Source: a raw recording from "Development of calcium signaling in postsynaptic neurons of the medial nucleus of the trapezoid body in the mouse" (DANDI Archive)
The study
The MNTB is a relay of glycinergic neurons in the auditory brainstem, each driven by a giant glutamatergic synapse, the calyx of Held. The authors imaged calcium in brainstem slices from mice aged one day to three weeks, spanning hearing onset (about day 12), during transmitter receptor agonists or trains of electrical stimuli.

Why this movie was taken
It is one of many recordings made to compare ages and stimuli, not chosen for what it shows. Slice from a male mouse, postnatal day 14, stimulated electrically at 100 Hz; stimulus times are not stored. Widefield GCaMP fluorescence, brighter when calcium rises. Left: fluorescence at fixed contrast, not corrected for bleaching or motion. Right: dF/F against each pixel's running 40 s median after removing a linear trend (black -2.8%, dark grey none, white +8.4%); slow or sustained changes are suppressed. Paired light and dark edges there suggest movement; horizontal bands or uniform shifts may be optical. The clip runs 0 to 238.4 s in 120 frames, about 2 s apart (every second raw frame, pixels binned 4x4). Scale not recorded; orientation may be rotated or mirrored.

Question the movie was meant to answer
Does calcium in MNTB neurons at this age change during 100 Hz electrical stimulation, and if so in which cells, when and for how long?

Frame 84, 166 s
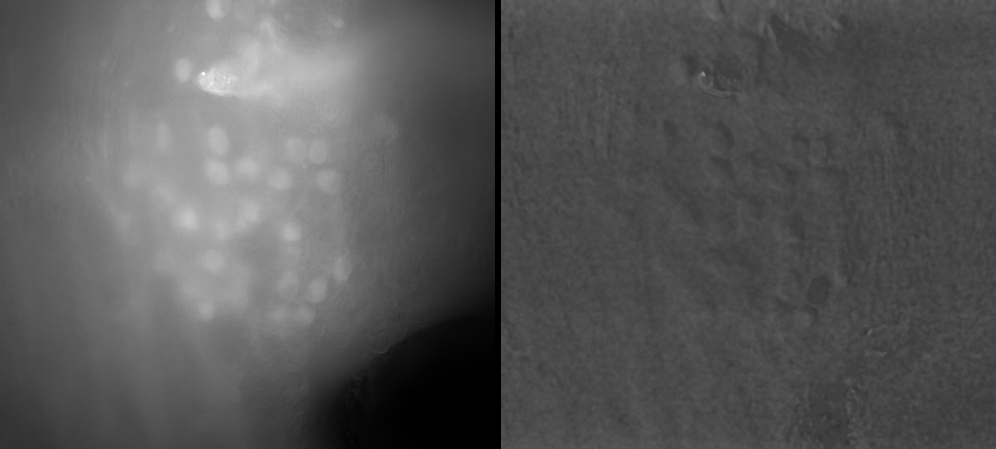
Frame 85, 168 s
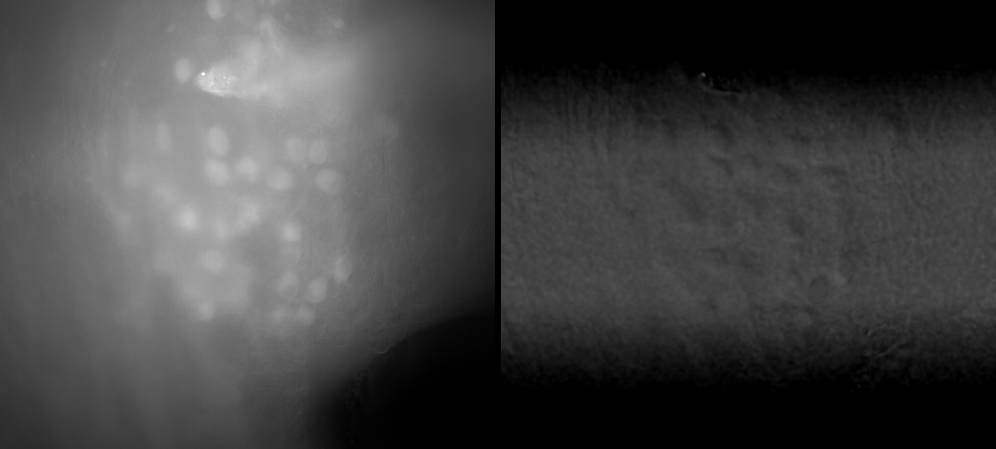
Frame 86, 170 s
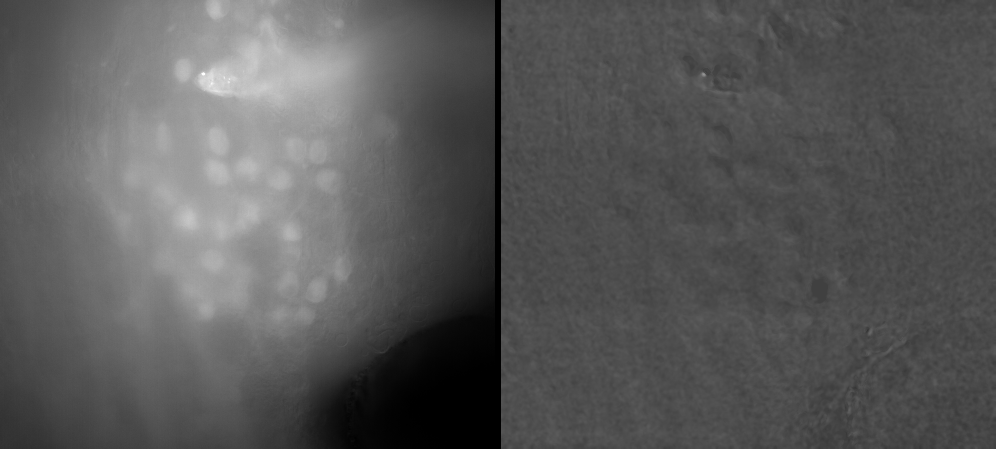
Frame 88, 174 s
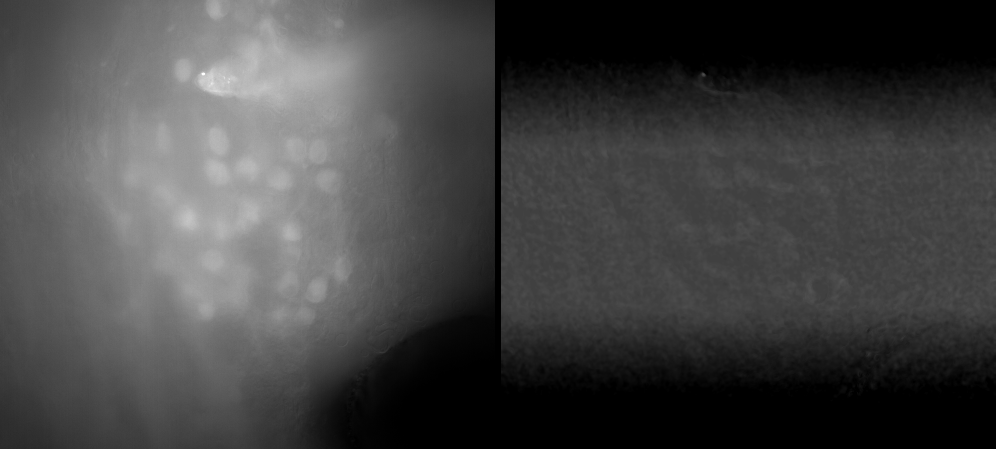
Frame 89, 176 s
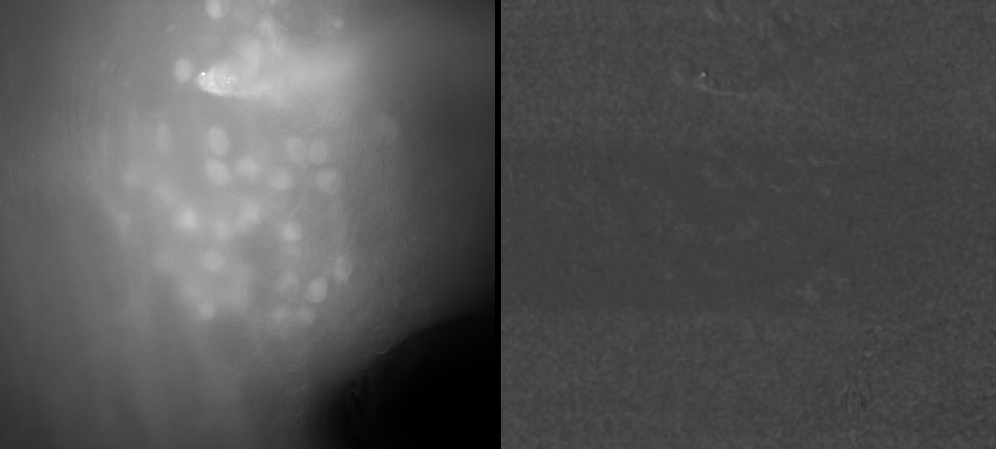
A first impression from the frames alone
One strong responder slowly reloads with calcium about a minute after the transient and does not recover. Seen: this soma's raw glow stays about 6% above adjacent tissue until about 150 s, climbs to about 11% by about 184 s and remains near 10% at the end. None of its three equally loaded neighbours does so. In dF/F the cell is first dark, then faintly light, then flat, as expected when a running median follows a sustained rise. Established: heavily loaded neurons can undergo delayed calcium deregulation, and slices contain injured calcium-loaded cells. Inference: this may be late failure of calcium control, membrane leak or persistent firing in one cell. A causal link to the earlier load is a guess from one cell.

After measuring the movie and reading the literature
One neuron slowly brightens after the stimulus
About a minute after four strongly responding auditory brainstem neurons had settled, one of the four slowly brightened again and stayed bright to the end of the recording; whether the stimulus caused this is untested.

The tests that would settle the cause could not be run: no voltage record, death marker, unstimulated control or later recording of this slice was available. What follows is an observation on one cell.

In this P14 slice, four neurons near the tissue edge responded strongly to the presumed 100 Hz train at about 90-98 s and then relaxed. One of the four later brightened again. Its brightness above the surrounding ring was about 7.5% around the response, 12.7% at the evoked peak and 13.3% at about 195 s. The rise was half complete at 168 s and 90% complete at 180 s. Its late step was about 17 units; the same measure at 300 other tissue positions had SD 0.54 and maximum 2.18. The other three strong responders did not share it.

Focus did drift, and the first foot of the rise is probably optical. The cell's outline also grew about 11% and softened slightly during the main phase, so some swelling or defocus is possible. But background-subtracted light nearly doubled, the raw core rose as its ring faded, and the rise is present without motion correction and under three display curves. 'Does not recover' is too strong: about 16% of the rise was lost by the end. A neuron at another depth under the same pixels cannot be excluded.

Whether the earlier load caused this is open. None of the five other movies shows response, recovery and reload in one cell. One P7 movie, rec_16244221, has one clean slow rise before its response and three late rises, two of them less secure or small. These cells showed no evoked signal above their ring, so they may differ from this one, and earlier trains may have preceded the clip. Apparent early rises in rec_16244195 came with loss of sharpness and no longer count as clean.

The best reading is a spontaneous or injury-related calcium elevation in one slice neuron; train-triggered deregulation and reversible prolonged firing each remain possible.

The source paper averages 8-12 cells and integrates until return to baseline; the passages read mention no such cell, and its figures were unavailable. The nearest known work is PMC11232372, on calcium-filled neurons in injured acute slices; stochastic late deregulation is known in glutamate-treated cultures (PMC9313431). What is left as new is seeing one previously responsive MNTB neuron become bright, n = 1. Such a cell could distort an averaged trace (inference).

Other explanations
Train-triggered delayed calcium deregulation: about 20%. For: T was a strong responder, the half-rise came about 75 s after the response, and the rise was sustained. Against: 3 of 4 strong responders did not do it, 0 of 5 other movies show the sequence, and one clean comparable rise preceded its clip's response. Needs unstimulated controls and repeats.
Reversible prolonged firing or plateau depolarisation: about 20%. For: slow partial decay at the end, and slow decline of the pre-response example. Against: nothing direct. Needs a voltage record.
Focus, motion or swelling as the whole cause: about 5%. For: drift is real, T's area grew 11%, and the foot is shared. Against: integrated light nearly doubled, neighbours did not follow, and the result is the same with motion correction off (16.0 -> 37.1).
Bleaching or display artefact: <2%. Raw core rose, and the result holds for three display curves.

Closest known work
Nearest: PMC11232372 (opened). Acute neonatal mouse neocortical slices contain calcium-overloaded 'GCaMP-filled' neurons, most abundant near cut surfaces, increasing with incubation and unresponsive to stimulation. Same: acute slice, GCaMP, persistently bright single somata. Differs: cortex, with propidium iodide as a death marker. Left as new: watching one previously responsive MNTB neuron turn bright; n = 1.
PMC9313431 (opened): delayed calcium deregulation in cultured cortical neurons in 100 uM glutamate, stochastic from cell to cell; it also lists spontaneous and reversible cases. Differs: culture, toxic prolonged agonist, about 30 min delay in the representative cell.
PMC4916329 (opened passages): 7 of 38 cortical neurons had a stimulation-induced effect accompanied by large sustained depolarisation after minutes of spiking. Differs: voltage, current injection.
PMC5304411 (abstract only): PMCA2 is key to MNTB calcium clearance; no late rise mentioned.

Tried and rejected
Focus as the whole explanation: explains the early foot only.
Processing: three display curves, with and without motion correction, all give the rise; no saturated pixels near T. The rise is in the left panel at fixed contrast, so the running median did not create it. Two-second subsampling and 4x4 binning cannot make a 40 s rise, but subsampling may have missed the true evoked peak. Widefield imaging mixes depths, so a neuron just above or below T cannot be excluded.
Step detector, 180 blobs in five electrical movies: 9 rises before and 5 after the response window (86 s and 76-122 s sampled). One late hit (main 377,350) is a tissue-edge artefact. Six of the 9 early hits are in rec_16244195, which drifted up to 12 px; cell (290,215) there lost sharpness (0.306 -> 0.197) and (182,51) lost it too (0.202 -> 0.143) as they rose, so I no longer count them as clean. The detector gives no rate and no test of cause.
Late riser rec_16244221 (329,340) also lost sharpness (0.220 -> 0.178), so it is less secure; (228,213) did not (0.174), but its rise is mainly against a fading ring (core -0.1%, ring -2.9%).
Searches found no report of this case.

